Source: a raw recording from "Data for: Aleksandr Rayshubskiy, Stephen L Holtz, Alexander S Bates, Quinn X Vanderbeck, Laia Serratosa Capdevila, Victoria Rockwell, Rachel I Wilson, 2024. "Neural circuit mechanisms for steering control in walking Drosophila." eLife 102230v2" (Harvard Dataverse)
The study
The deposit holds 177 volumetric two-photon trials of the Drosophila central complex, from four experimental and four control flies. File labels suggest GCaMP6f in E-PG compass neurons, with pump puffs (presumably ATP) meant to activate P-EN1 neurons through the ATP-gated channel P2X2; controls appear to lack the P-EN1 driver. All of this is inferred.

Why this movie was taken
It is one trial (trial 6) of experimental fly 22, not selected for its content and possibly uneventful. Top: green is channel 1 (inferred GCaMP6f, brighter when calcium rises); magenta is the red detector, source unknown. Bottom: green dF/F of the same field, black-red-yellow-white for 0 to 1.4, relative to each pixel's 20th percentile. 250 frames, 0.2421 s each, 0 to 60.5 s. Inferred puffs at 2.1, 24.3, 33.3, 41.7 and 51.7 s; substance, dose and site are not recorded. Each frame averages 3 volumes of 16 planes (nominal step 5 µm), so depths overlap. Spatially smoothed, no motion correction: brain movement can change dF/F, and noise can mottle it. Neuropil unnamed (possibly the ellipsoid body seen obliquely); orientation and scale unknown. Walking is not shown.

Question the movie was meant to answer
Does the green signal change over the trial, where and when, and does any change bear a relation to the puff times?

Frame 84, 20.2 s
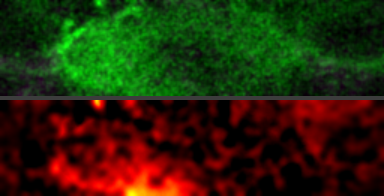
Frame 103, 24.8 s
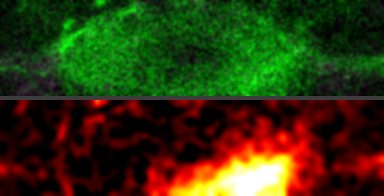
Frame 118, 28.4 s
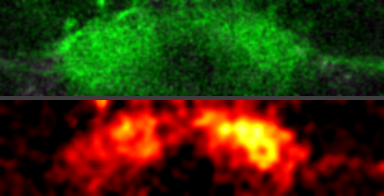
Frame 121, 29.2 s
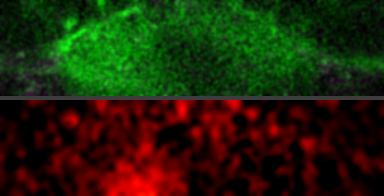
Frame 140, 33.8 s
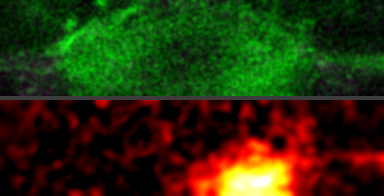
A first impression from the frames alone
The E-PG bump tends to return to the near flank after each displacement, as if that heading were preferred. Seen: before puffs 2 to 5 the last clear activity was on or included the near flank (20.2 to 22.4 s, 29.9 s, 36.0 to 37.9 s, 51.5 s). Each puff put activity low in the far flank. Near-flank or near-side lower activity then reappeared each time: about 29.2 to 29.9 s after puff 2, 34.7 and 36.0 s after puff 3, 43.7 to 44.9 s after puff 4, and 58.6 s after puff 5. Return time varied from about 1 s to 7 s. After puff 1 the near flank regained a strong bump only near 20 s. Inference: a variable delay fits a corrective turn back to a goal heading better than passive relaxation of the ring, and the study concerns steering. A habitual heading, an anchoring visual cue or chance could give the same pattern. Walking is not shown.

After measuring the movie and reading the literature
Compass signal often moves back after puffs
Each puff throws the fly's internal compass signal to the same spot and it is seen on the other side within 8 seconds after 4 of 5 puffs, but random times give the same rate, and the source paper already reports the jump and the corrective turn.

First, what could not be tested: walking is not in these files, so whether a turn brings the compass bump back is untested. The test that could be run, whether the near flank is revisited more than at random times, came out against the claim in this movie.

Seen. The E-PG bump is the fly's internal compass needle; puffs stimulate PEN1 neurons that push it. After frame registration, 5 of 5 puffs put activity at the lower right of the ring (302-338 deg; p=0.008 against shifted times). Left or lower-left activity then reappears within 8 s after 4 of 5 puffs, at +1.2 to +6.8 s; after puff 1 it takes 17.7 s. The first reader's times are right, except that 34.7 s falls in a brain-movement event.

Against. Only 2 of 5 puffs found a clear left bump; before the others the visible ring was nearly silent. Shifted puff times give 0.82 hits against 4/5 observed (p=0.92), and other thresholds agree. With so high a chance rate, five puffs have little power. After puff 3 activity stays longer on the top/right arc than on the left. Phase afterwards is no closer to the pre-puff phase than to permuted ones (p=0.71, six puffs).

Other movies. The jump repeats in 3 of 3 puffed experimental movies. A left excess afterwards is significant in 1 of 3 (fly 17, p=0.020 on a continuous index, not by threshold hits), and there only 1 of 4 puffs had a left bump beforehand, so it looks like a stereotyped sweep rather than a return. Trial 5 of fly 22 is suggestive (4/4, p=0.09); fly 19 is at chance. The control's jump is weak (0.34 vs 0.30).

Imaging. Averaging over depth and three volumes, with the lower ring cropped, can make the bump seem to vanish or split between flanks, which weakens every 'silent' and 'return' call; it would not create puff-locked jumps.

Source. PMC12279373 reports the bump jump, compensatory turn and return in 40% of trials with variable delay. It also says the bump lands at the same place each time and that puffs were timed by hand to maximise the jump; I infer that the pre-puff position is therefore partly chosen by the experimenter.

A side lead, that brain movement marks the bump's departure (6 of 6 events here), failed in fly 17 (5 of 14) and was not significant in trial 5.

Verdict: a known phenomenon; a preferred near flank is not shown.

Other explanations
Probabilities overlap with the best explanation.
1) Most returns in this movie are corrective turns to a preferred heading (reader): about 0.3. For: paper reports such turns, bump back at its initial location in 40% of trials, delay more variable than in earlier work. Against: only 2 of 5 puffs had a left bump to return to; revisit at chance; the decisive test (turning) cannot be run.
2) Stereotyped rotation after the puff, independent of pre-puff heading: about 0.2. For: fly 17 sweeps left after 4 of 4 puffs although only 1 of 4 had a left bump before (index 0.49; others 0.05, 0.09, 0.18). Against: puff 2 here goes over the top/right arc first; fly 19 shows no left sweep at 1.2-4 s (0.10 vs 0.27).
3) Visual anchoring: about 0.1, untestable here.
4) Artefact. Brain movement: explains single frames only (about 0.05 overall). Projection: each frame averages 16 planes and 3 volumes and the lower ring is cropped, so depths overlap and sub-0.24 s motion is lost; this can make a bump seem to vanish or to occupy both flanks, but would not by itself produce puff-locked jumps. The 20th-percentile baseline inflates dim lower sectors.
5) Passive relaxation: about 0.1; variable delays and full sweeps argue against, not tested directly.

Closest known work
Nearest: PMC12279373 (opened; the source). Same preparation, jump and return, with walking and DNa02 recorded; nothing in the first reader's finding remains new beyond a claim of one preferred flank, which is not supported here.
PMC10881393 (opened): +/-90 deg virtual rotations move the EPG bump and flies typically turn back to the previous heading; differs in using bar jumps.
PMC10881397 (opened): jumps of a virtual environment often cause the fly to turn back to its goal; different perturbation and cells.
PMC12714015 (abstract excerpt only): consistent goal angle for days to weeks.
Green et al. 2019 (cited by the source for the same manipulation) did not appear in the searches and was not opened.

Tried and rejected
First registration call failed on an argument, redone in a check. First population-vector decode over-weighted dim cropped lower sectors; replaced by sectors scaled to their 98th percentile, which makes trial 5's upper sectors noisy. The movement lead gave combined p=0.006 over two fly-22 trials and jitter p=0.011 at +/-1.5 s, but whole-pattern change at events was ordinary (mean percentile 0.58) and the lead failed in trial 5, fly 17 and the control; rejected as a general claim. An earlier statement that the control has no puff-locked jump was too strong: its response is weak (p=0.064 mean, p=0.040 peak). Ring geometry in flies 17, 19 and 04 was set by eye.

